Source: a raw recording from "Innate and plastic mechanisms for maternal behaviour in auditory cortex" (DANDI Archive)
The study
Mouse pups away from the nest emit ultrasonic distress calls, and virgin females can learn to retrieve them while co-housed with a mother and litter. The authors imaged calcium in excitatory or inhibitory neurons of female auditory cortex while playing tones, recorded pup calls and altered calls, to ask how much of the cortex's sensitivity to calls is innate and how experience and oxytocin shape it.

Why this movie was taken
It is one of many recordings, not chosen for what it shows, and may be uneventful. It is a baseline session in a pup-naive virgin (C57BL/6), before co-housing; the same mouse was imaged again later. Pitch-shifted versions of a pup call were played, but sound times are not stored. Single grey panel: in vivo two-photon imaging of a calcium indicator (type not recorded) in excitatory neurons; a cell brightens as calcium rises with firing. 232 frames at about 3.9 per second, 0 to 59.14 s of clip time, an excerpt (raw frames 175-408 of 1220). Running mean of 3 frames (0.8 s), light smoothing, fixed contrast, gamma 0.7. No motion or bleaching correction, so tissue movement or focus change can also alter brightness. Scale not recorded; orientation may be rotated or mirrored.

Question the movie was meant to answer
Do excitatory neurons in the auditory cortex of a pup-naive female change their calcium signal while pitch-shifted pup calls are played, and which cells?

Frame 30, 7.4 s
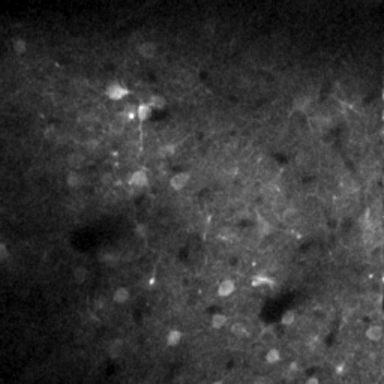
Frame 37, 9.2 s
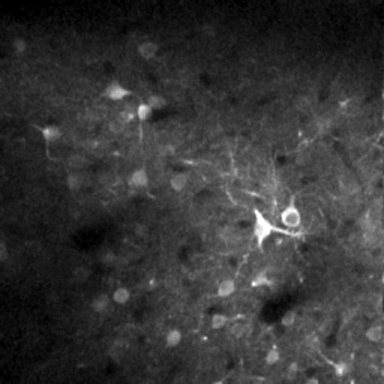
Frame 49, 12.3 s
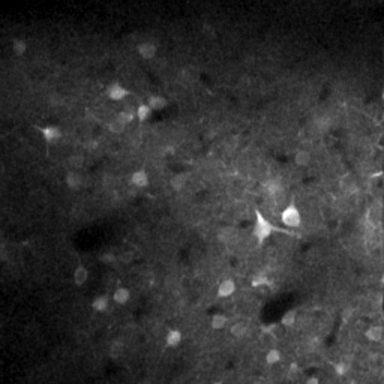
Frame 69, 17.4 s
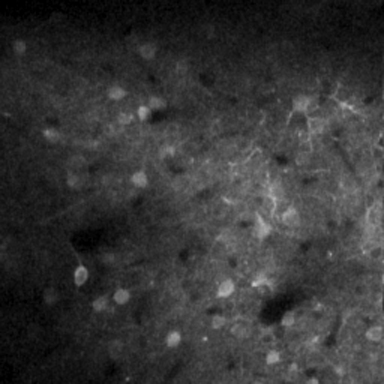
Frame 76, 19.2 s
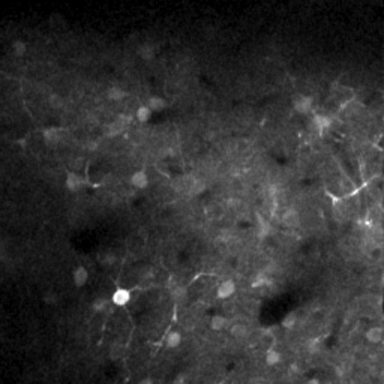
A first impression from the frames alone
Sparse ensembles may repeat every third sound cycle (about 30-31 s). The notes call most firing irregular or chance relative to the 10.2 s cycle, but several cells seem to recur at about three times that interval. After broad responses 2 and 5, the round soma begins to rise near 17.7 and 48.6 s, the curved dendrite beside the touching pair shows by 19.2 and 49.9 s, and the lower-gap soma brightens by 20.2 and 50.7 s, in the same order. The polygonal neuron is a ring near 15 and 20 s and active again near 45 and 50 s. With broad responses 1 and 4, the soma beside the one above the large gap stands out at 7.4 and 38.1 s, and the branched neuron bursts from about 8.7 and 37.9 s. The ring-shaped soma appears near 13 and 43.8 s. Inference: a repeating sequence of sound variants could give each variant its own add-on cells on top of a common response. Against it: the multi-process cell, the thick forked dendrite and the upper cell of the touching pair do not repeat at this lag, the clip holds fewer than two such periods, and the pattern was found after looking at many cells.

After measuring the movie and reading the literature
Sound responses may repeat every third trial
In one minute of recording from a pup-naive mouse, activity in the hearing cortex looked most alike three sounds (about 31 s) apart, as a fixed order of three altered pup calls would give, but it is not shown that each call adds its own small group of cells.

The decisive test, the full 1220-frame file with its stimulus log, could not be run, and the test of late cells came out against the claim. This minute holds fewer than two three-trial periods, so the evidence is two pairs of trials.

What is seen: broad responses start every 40 frames (10.24 s). Maps of brightening cells and dendrites are most alike 118-122 frames apart, well above 40, 80 and 160. Both complete three-apart pairs (r 0.45 and 0.39) exceed all eight other pairs (at most 0.12). Shuffling trials within each of 83 sources gives p=0.003; independent circular shifts give p=0.017. Five of the seven structures that the reader named recur roughly as described. The polygonal neuron and the ring-shaped soma do not.

What is inferred: a fixed order of three sounds. The raw file name contains '6st_3st_9st', most simply three pitch shifts. The size of the whole-field response cycles visibly in threes in all three pitch-shift movies, clearest in NV43 (37, 9, 39, 31, 8, 40%), with a misfit last trial in NV37. With six trials this can reach only p=0.067 per movie, and the three control movies reach that value at a few arbitrary phases, so it supports the idea without proving it. Two of three controls lack the 120-frame peak; one prototypical-call movie has a weak one. I put a three-sound order at about 0.78.

What is not shown: that each sound has its own later cells. Counting sources shared between trials, late events favour three apart only weakly (p=0.07), and not when any lag is allowed (p=0.28). With the reader's cells masked, the early response still repeats (p=0.0005) but the 1.5-5 s response does not (p=0.24); that mask does remove the best repeaters, so it is a harsh test. Early on, trials 2, 3 and 5 share one pattern, giving two groups rather than three. NV43 shows no three-apart cell pattern (p=0.45), and several equally bright cells here fire once. A shared response whose size varies with the sound explains most of this.

Small image shifts near 19 and 50 s, 31 s apart, are an uncomfortable match. A similar shift at 29 s lacks the burst and quiet tissue barely moves, so focus change is an unlikely main cause, but sound-linked arousal is open. Averaging and contrast cannot create a 120-frame repeat; the short excerpt can make chance look regular.

The nearest paper opened (PMC7459331) reports sparse bursting cells for trained sounds, largely absent in untrained mice. Only their presence in a pup-naive mouse would be new, and that is untested. The source paper was not readable.

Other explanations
1) Chance recurrence of sparse bursts, picked by eye: unlikely for population similarity (p 0.003-0.017) but live for the late cells (p=0.07 at lag 3, 0.28 over any lag; 0.24 without the reader's cells). About 0.6 for at least some of those cells; about 0.12 for the whole lag-3 pattern.
2) Shared sound response whose size differs by variant, no variant-specific cells: fits NV43 and the early pattern shared by trials 2, 3 and 5 here. About 0.5; overlaps with the main explanation.
3) Movement or focus change: global shift reaches -0.8 px near 19.2 and -0.7 near 50 s, 31 s apart, and a patch near the lower gap also moves (-0.5 and -0.9 px). But a -0.6 px dip at 29 s has no such burst, a quiet patch moves <=0.2 px, and isolated cells rise steeply and decay over seconds. About 0.05 as main cause; movement or arousal as a co-driver is not excluded.
4) Intrinsic 31 s rhythm: does not explain locking to multiples of 40 frames. About 0.03.
5) Four-sound order (71b plus three shifts): predicts 160; observed 0.016 against 0.040 at 120. About 0.05.

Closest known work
Nearest: PMC7459331 (opened, passages). In mouse A1 layer 2/3 sparse cells (about 5%) burst to a trained complex sound, with distinct subsets for different chords; such bursts are largely absent in untrained mice. Same: sparse, strongly active, possibly sound-specific cells. Differs: training, known sounds, many trials. Left as new, if true: such cells in an untrained, pup-naive mouse for pitch-shifted pup calls; not shown here.
PMC5830453 (opened, passages): A1 neurons respond similarly to all pup calls and differently to wriggling calls and male calls; electrophysiology under anaesthesia, no pitch shifts. It argues mildly against strongly variant-specific cells.
PMC8387235 (opened, passages): oxytocin neurons and cortical plasticity to pup calls; no trial-order or ensemble result in the passages read.
PMC2214813 (not opened, opening seen): sparse representation of sounds in unanaesthetised auditory cortex.

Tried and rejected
Held-out test, frames before the first complete trial: local maximum at 121 for frames 14-27 (0.072), equalled at lag 200 (0.070); lag 190 wins for frames 0-14 (0.148): not decisive. Start of trial 6 resembles trials 2, 3 and 5 about equally (0.51-0.59), no use for lag 3. Window 20-36 frames: raw-brightness lag-3 excess, gone when only rises count (20-40 frames p=0.21), so slow decay made it. Sources away from the reader's cells, lag-3 counts: p=0.03, but 0.18 over any lag. Response-size permutation cannot go below p=0.067 with six trials, and controls also reach it. Dropping random sources instead of the reader's leaves late lag-3 count 2.7 (from 3.0, lowest 1.5), and dropping the reader's leaves 2.5, so that count was not driven only by the reader's cells. Processing: a 3-frame running mean, light smoothing and fixed contrast cannot create a 120-frame repeat, though they blur onset times by about 0.8 s; excerpting to 232 of 1220 frames does limit it to two pairs and could make chance look periodic; a single optical plane can split one neuron into several sources. Null caveat: 83 clusters and 24 px blocks are treated as independent.

